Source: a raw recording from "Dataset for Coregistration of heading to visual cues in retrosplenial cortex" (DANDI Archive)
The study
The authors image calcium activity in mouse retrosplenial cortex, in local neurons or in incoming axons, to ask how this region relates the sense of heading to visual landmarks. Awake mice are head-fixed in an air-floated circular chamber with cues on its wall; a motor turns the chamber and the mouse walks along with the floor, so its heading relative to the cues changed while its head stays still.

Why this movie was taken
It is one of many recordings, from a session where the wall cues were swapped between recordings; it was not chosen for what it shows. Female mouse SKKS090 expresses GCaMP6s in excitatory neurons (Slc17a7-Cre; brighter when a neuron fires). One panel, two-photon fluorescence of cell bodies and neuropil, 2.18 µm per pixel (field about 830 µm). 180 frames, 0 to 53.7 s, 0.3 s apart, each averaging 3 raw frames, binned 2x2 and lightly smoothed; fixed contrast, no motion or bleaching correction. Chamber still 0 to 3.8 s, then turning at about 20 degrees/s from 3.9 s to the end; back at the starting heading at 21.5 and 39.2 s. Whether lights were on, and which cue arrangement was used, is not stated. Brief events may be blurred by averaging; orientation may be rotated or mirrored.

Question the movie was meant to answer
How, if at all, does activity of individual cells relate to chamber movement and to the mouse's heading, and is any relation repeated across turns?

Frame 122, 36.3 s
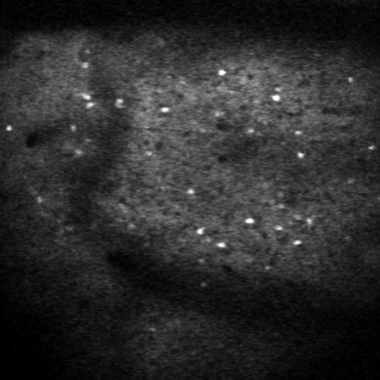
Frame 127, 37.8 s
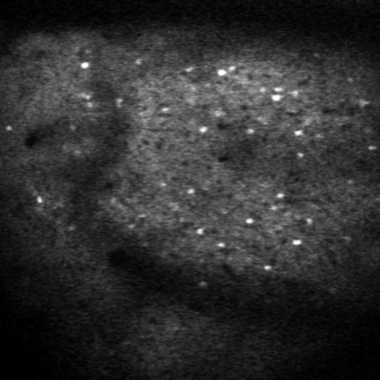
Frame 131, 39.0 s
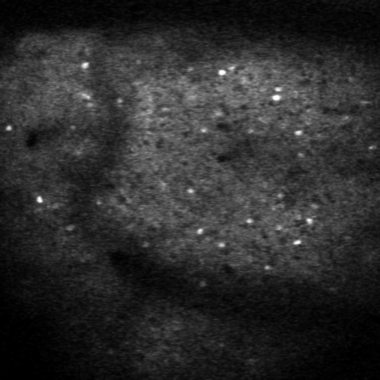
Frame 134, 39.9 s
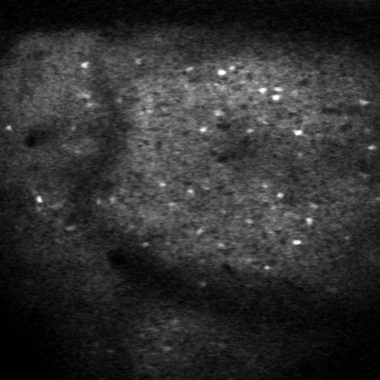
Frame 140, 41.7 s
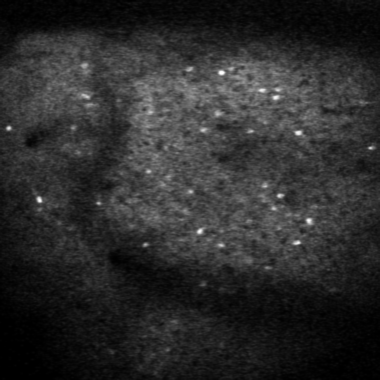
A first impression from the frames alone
Extra members of the turn-two pattern reappear together in the last frames at nearly the same heading. Beyond the group followed in the notes, several cells visible at 35.1 to 36.3 s (about 275 to 300°) are dim or absent for much of turn three and are visible again at 53.1 to 53.7 s (about 285 to 295°). They include an upper cell and a left-central cell that are both seen at 35.1 s and again at 53.7 s. Two long-lit turn-two cells also return weakly. This looks like partial reinstatement of a population pattern, not only a match in two or three cells. The rival reading is that focus returned to a similar plane, since dark somata are sharp in these frames. A heading-locked posture or walking change could move the brain in the same way each turn.

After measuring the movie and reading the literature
Same cells light up together one turn later
In a mouse whose surroundings were slowly turned around it, about a dozen brain cells that were lit together at one heading were dim just before, and lit up together again, one full turn later, but this was seen clearly once in one recording, so it is not known whether the heading caused it.

First, what could not be done. Deciding whether heading causes this return needs more turns, a record of gait or arousal, and a structural channel. None is available here, and the one extra heading test I could run came out against.

The reader's observation holds. Five of the six scattered cells named are bright at 35-36 s, dim through most of turn three and bright again at 53-54 s, at headings that agree within a few degrees; the mid-lower cell also returns but had stayed lit for much of turn three. The matching of names to cells is mine. Of 42 ROIs lit at turn two, 30 had dimmed and 12 of those came back; 18 did not. Former members near baseline relit in 10 of 27 cases, others in 6 of 121.

The return is part of an exchange at about 52.2 s, with roughly 20 ROIs rising and 20 falling depending on the criterion. Of 18 that switch on, 13 were lit one turn earlier, and 11 had come on within 0.9 s of 34.5 s; of 16 that switch off, none was lit then.

Focus remains a serious rival. The background texture also matches, the pattern of dark holes matches at the 98.5th percentile, and texture changes sharply at the switch. Against it, falling cells fade over about two seconds, mean hole contrast is flat, frames with the same lateral shift at 46-49 s lack the cells, and local shifts do not match. The background match fades with distance from ROIs, though not monotonically with distance from lit cells.

Heading locking has mixed support. Four of 215 cells came on near 265 degrees in all three turns, above one null but within reach of another, and 7.0% of ROIs repeat their tuning against 2.7% in the null. But long-lit members first came on at other headings, the one-turn ridge is not significant, and cells do not share onsets most at equal headings. None of five other movies repeats it cleanly; rec_16005557 shows a small ridge above its null and rec_16005572 its highest onset sharing at equal heading.

The source paper, the nearest I opened, reports RSC cells tuned to heading across turns (14.2%); I found no single-event group return there. What is left is one partial return of a neuron group, once in six movies, with an undecided cause. Gait or arousal is plausible, since locomotion strongly modulates this area, but untested.

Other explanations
1. Axial focus or brain motion (about 23% as main cause). For: background texture matches too (99.99th percentile), which meets the reader's refuting condition in part; hole-depth pattern match at the 98.5th percentile; texture change at 52.2 s at the 99th percentile; cell and background similarity correlate 0.82 over long-lag pairs; x shift agrees between turns 2 and 3 (r=0.49); shift explains 32% of core variance, and core cells were 0.35-0.62 active at the same shift at 34.5-34.8 s. Against: slow decays, flat mean hole depth, unmatched local shifts, 46-49 s frames, dark-hole texture slightly closer to the preceding frames (0.78) than to turn two (0.75). The background match falls with distance from ROIs (0.207 to 0.028), but distance from lit cells is not monotonic (0.083, 0.032, 0.047, then -0.001 beyond 35 px). Not excluded.

2. Change of gait or arousal, not heading (part of the 65%). For: two-way, population-wide switch; in rec_16005557, same mouse, 17 cells share onsets 546 degrees apart. Nothing measured tests it.

3. Ordinary heading-tuned cells (about 12% for the whole group; more likely for a few cells such as (199,231), with onsets at about 17.4, 34.2 and 52.2 s).

4. Chance: unlikely for coactivation (Fisher p=0.00003, independence assumed), but recurrence at one turn is one event, chosen after looking.

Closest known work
Nearest, opened: PMC10082791, the source paper. Same: RSC cells active at the same heading on repeated chamber turns, and population heading decoding. Differs: trial-averaged tuning, not a single-event group return. Left as new: one description of 12 of 30 dimmed ROIs returning together with a two-way switch; too little for a new principle.
PMC10932540 (opened in part): mouse RSC and ADn head-direction ensembles shift in a coordinated way with cues; freely moving electrophysiology; no such switch in the passages read.
PMC7438634 (opened in part): locomotion modulates RSC neurons strongly; no chamber rotation; bears on the state rival.
PMC7318612 (opened in part): axial shifts of several microns change fluorescence, with somata said to change relatively little; bears on the focus rival.
PMC5557927, PMC8376248, PMC7064342: abstract openings only; RSC place-like ensembles in sequences, recurring visual-cortex ensembles, landmark-anchored RSC codes.

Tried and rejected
Whole-clip one-turn ridge in this movie: not significant. The same test in rec_16005540 is unusable: its shift null (0.166) exceeds the data (0.056), with large motion. Heading-specific onset sharing: no peak at equal heading in this movie. Lateral shift as full explanation: 32% of variance. Return to a specially sharp plane: mean hole depth flat. Following the cells into rec_16005552 or rec_16005557: registration correlation 0.12 and 0.42, too weak. Raw lag curves are dominated by slow drift. Checks failed on a software error and were rerun as 15 and 16.

Could handling of the data have produced it? Averaging 3 raw frames, 2x2 binning and light smoothing cannot create a group lit for seconds, but blur onset order below about 0.3 s. This is one optical plane, so out-of-plane cells may enter or leave. The excerpt gives 2.8 turns and stops during the event: its duration and later repeats are unseen. Saturated pixels are about 0.02%.

